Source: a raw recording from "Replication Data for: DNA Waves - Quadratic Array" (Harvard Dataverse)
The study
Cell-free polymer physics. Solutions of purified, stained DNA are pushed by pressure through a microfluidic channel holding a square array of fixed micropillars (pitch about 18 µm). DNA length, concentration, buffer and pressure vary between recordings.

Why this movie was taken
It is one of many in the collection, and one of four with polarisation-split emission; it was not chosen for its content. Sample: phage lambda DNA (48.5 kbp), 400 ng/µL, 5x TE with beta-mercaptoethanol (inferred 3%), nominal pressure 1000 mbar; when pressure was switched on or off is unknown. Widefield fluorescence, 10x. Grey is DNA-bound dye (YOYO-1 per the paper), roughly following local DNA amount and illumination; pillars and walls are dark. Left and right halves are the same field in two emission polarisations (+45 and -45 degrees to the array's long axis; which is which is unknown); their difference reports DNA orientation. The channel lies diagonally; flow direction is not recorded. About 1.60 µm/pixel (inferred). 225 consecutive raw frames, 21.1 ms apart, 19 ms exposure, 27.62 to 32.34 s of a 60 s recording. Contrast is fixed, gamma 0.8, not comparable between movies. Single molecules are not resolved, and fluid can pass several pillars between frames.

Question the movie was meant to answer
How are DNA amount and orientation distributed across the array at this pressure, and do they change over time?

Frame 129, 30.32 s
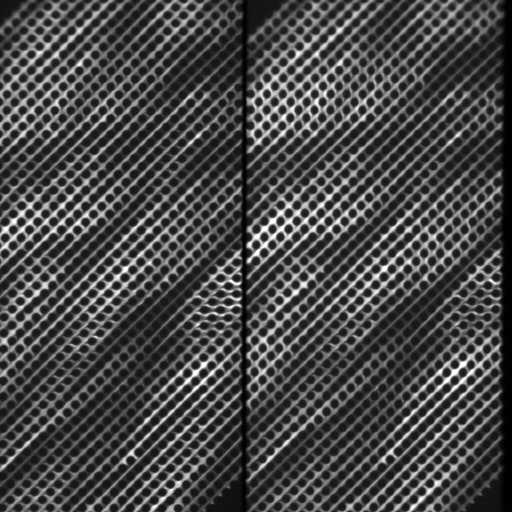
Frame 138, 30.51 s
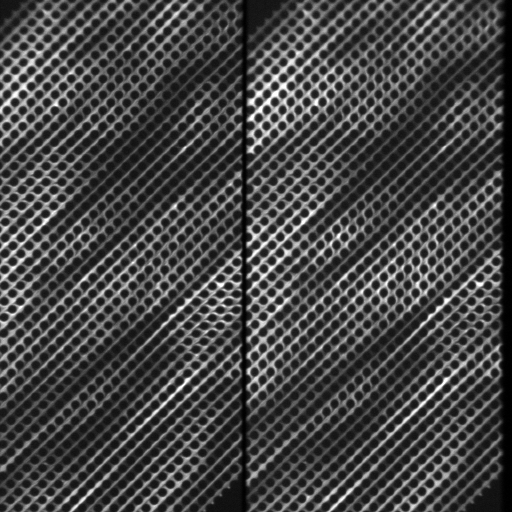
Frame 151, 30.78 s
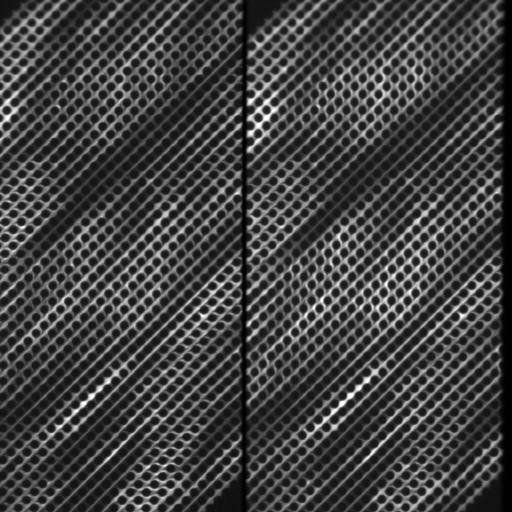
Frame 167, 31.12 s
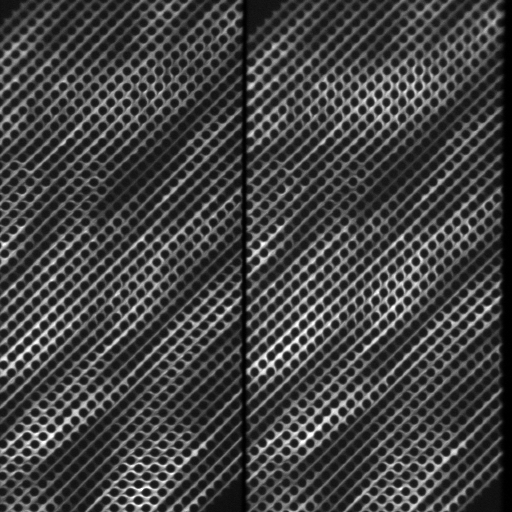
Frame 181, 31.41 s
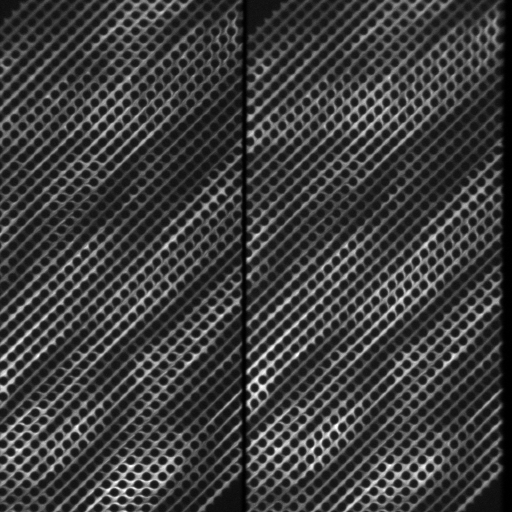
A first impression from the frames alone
A single DNA-rich lane becomes a beaded segment, then a linked patch, then two oppositely tilted branches. Seen: a thin streak (30.57 s) gives way to a knot with bright beads spaced one per pillar (30.72-30.84 s). Its rear barely moves while the bright segment lengthens ahead. Gaps on both sides then fill (30.99-31.12 s), and by 31.4 s flat strands lie on one flank and a compact steep cluster on the other. From the notes, the lanes' summed signal stays nearly constant after about 30.9 s while the source lane fades. Inference: stretched chains pile up where lane flow slows, and elastic stress then pushes them sideways both ways. A lane may thus go unstable through a beaded intermediate, making enrichment the source of new tilt domains. The central band splits similarly near 30.5 s, but the knot-fed patch after 31.73 s becomes mainly steep, so two-sided splitting is not obligatory.

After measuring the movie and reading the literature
One DNA-rich lane brightens, then spreads sideways
Once in a 4.7-second clip, DNA gathered into a bright beaded knot in a single lane between rows of pillars, and over about half a second the lanes on both sides filled one after another with DNA tilted away from it; what causes this is not known.

A crowded lambda DNA solution driven fast through round pillars is known to form waves: rich and poor domains whose molecules lean to one side or the other of the channel axis. The first reader saw one DNA-rich lane become a beaded knot, then a patch, then two oppositely tilted branches. I put every pillar gap on a lattice and followed it frame by frame.

The sequence is there, once. Lane 31 brightens two- to threefold within 8 frames, one bead per pillar; its front advances at about 0.5 mm/s and its rear at half that. Links then appear row by row: next to the knot in frames 144-153, then 152-159, 161-167 and about 169-178 on one side, and after a pause 164-175 and 173-181 on the other. Some of the nearest gaps had been linked before and refilled. Each outer row lights over eight or more pillars almost together, so the patch was not carried in ready-made. Afterwards DNA leans away from the lane on both flanks, by polarisation and strand shape.

The proposed cause fares worse. Lane 31 does not slow before the knot; it slows only later and briefly, and in the second event the knot lane does not slow at all. Linked regions are slower across the movie (rho -0.54), but several windows break the pattern, and this is correlation. Nor is enrichment clearly the origin of the tilt: the upstream flanks already lean toward lane 31 before the knot. My preferred reading is that two existing tilt domains meet on this lane, gather DNA, and fan out downstream. Flow direction and elastic forcing were not measured.

Nor is it a rule. Of 36 strong lane events, links rose in 8 of 19 testable, no more than at random places, and movie-wide the tilt around bright lanes has the opposite average pattern. Of three converging junctions that could be followed, two gave a bright lane and none passed the full test. Only one two-sided ordered fill exists, and the time-reversed movie gives two tiles against its four, so coincidence of passing waves remains a serious rival. The event near 32.1 s repeats streak, knot and mainly one-sided patch before the clip ends. The 25 mbar movie, nearly wave-free, cannot test repetition.

The source paper could not be opened. The nearest opened paper, PMC10893274, describes gap filling and shedding, switching tilt and lateral coupling. What is left as new is one lane-resolved case, worth checking in the full 60 s recording with tracers.

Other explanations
1. Chance overlap of passing waves that looks like spreading from a lane, about 30%. For: one two-sided ordered fill in the clip (4 overlapping tiles, 1 event); independent lane-shift null 0,1,0,0 tiles; the time-reversed movie gives 2 tiles, so the direction of the ordering is not statistically established. Against: it is centred on the strongest lane event of the movie.

2. First reader's mechanism (flow slows, chains pile up, enrichment then creates the tilt domains), about 12%. For: in this event knot, links and tilt follow in that order. Against: no slowing before the knot; converging tilt precedes it; in 36 strong lane events links rose in 8 of 19 testable (42%; random 46%) and tilt later diverged in 8 of 13 (random about 47%, mean near 0); links correlate with lane excess more strongly 10 frames before (0.28, just upstream) than after (up to 0.19).

3. Back-growth or refilling of a linked patch already present nearby or downstream, about 5%. For: row 30.5 partly linked before the knot, faint patch at about U26-31. Against: rows 28.5, 29.5, 32.5 and 33.5 were mostly dark beside the knot beforehand.

4. Display, saturation, focus, bleaching or ready-made patch advected from upstream, about 3%. Against: both halves agree, minor clipping, ordered onset map.

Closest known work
Nearest: PMC10893274 (opened, Results and Discussion read). Same: 400 ug/mL lambda DNA, quadratic array, 45-degree polarisation, two switching orientations, dark gaps between pillars with cycles of accumulation and shedding, lateral coupling in dense arrays; in the sparse array a shed blob triggers downstream vortices in its own column. Left as new: one lane-resolved event with measured knot, row-by-row delay and outward tilt on both flanks, and a movie-wide correlation of linking with slower texture.

PMC10603618 (opened): waves accompany abrupt DNA accumulation in gap vortices; 'lateral gradual buildup'; asks how pillar-scale behaviour synchronises. Differs: triangular pillars, no polarisation or lane-resolved event in the parts read.

PMC9611613 (passages): undulating and pulsing DNA streams in DLD arrays; no tilt domains.

Not opened: PMC5018825, PMC9709659 (search abstracts: elastic asymmetry at cross-slots and single cylinders).

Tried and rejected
- Braking before the knot: rejected in both events. In a check slowing with link filling is clear in lane 33 (2.8-3.0 to 0.3 pitches/frame, links 54 to 128), but lane 33 was also slow (0.8) at low links in frames 126-140; lane 31 reads 3.0 from frame 166 and lane 29 reads 1.1 while links are high; lane 34 changes speed with links flat. Readings near 3 are at the search limit.
- General rule knot, links, two-sided split: not found (36 events; upstream converging in 14 of 24 testable, 58%, random 51%; other counts under rivals).
- Converging junctions as predictor: 3 testable, 0 complete.
- Other two-sided ordered fills: none; time-reversed movie 2 tiles, one of four nulls 1 tile.
- Second event: one upstream flank tilted inward (P about 0.10-0.14), the other near zero; no divergence by frame 224.
- First velocity script failed; the replacement was checked on synthetic textures.
- Not tested: the reader's central band near 30.5 s and patch after 31.73 s; the other 55 s of the recording.
- Raw data limits: 19 ms exposure in 21.1 ms blurs about one pitch along fast lanes and could smooth streaks; widefield sums the channel depth, so stacked DNA could mimic merging; the patch reaches the field edge near U=28-31. None readily makes an ordered lateral fill over 30 frames, but the excerpt could make a rare coincidence look special.

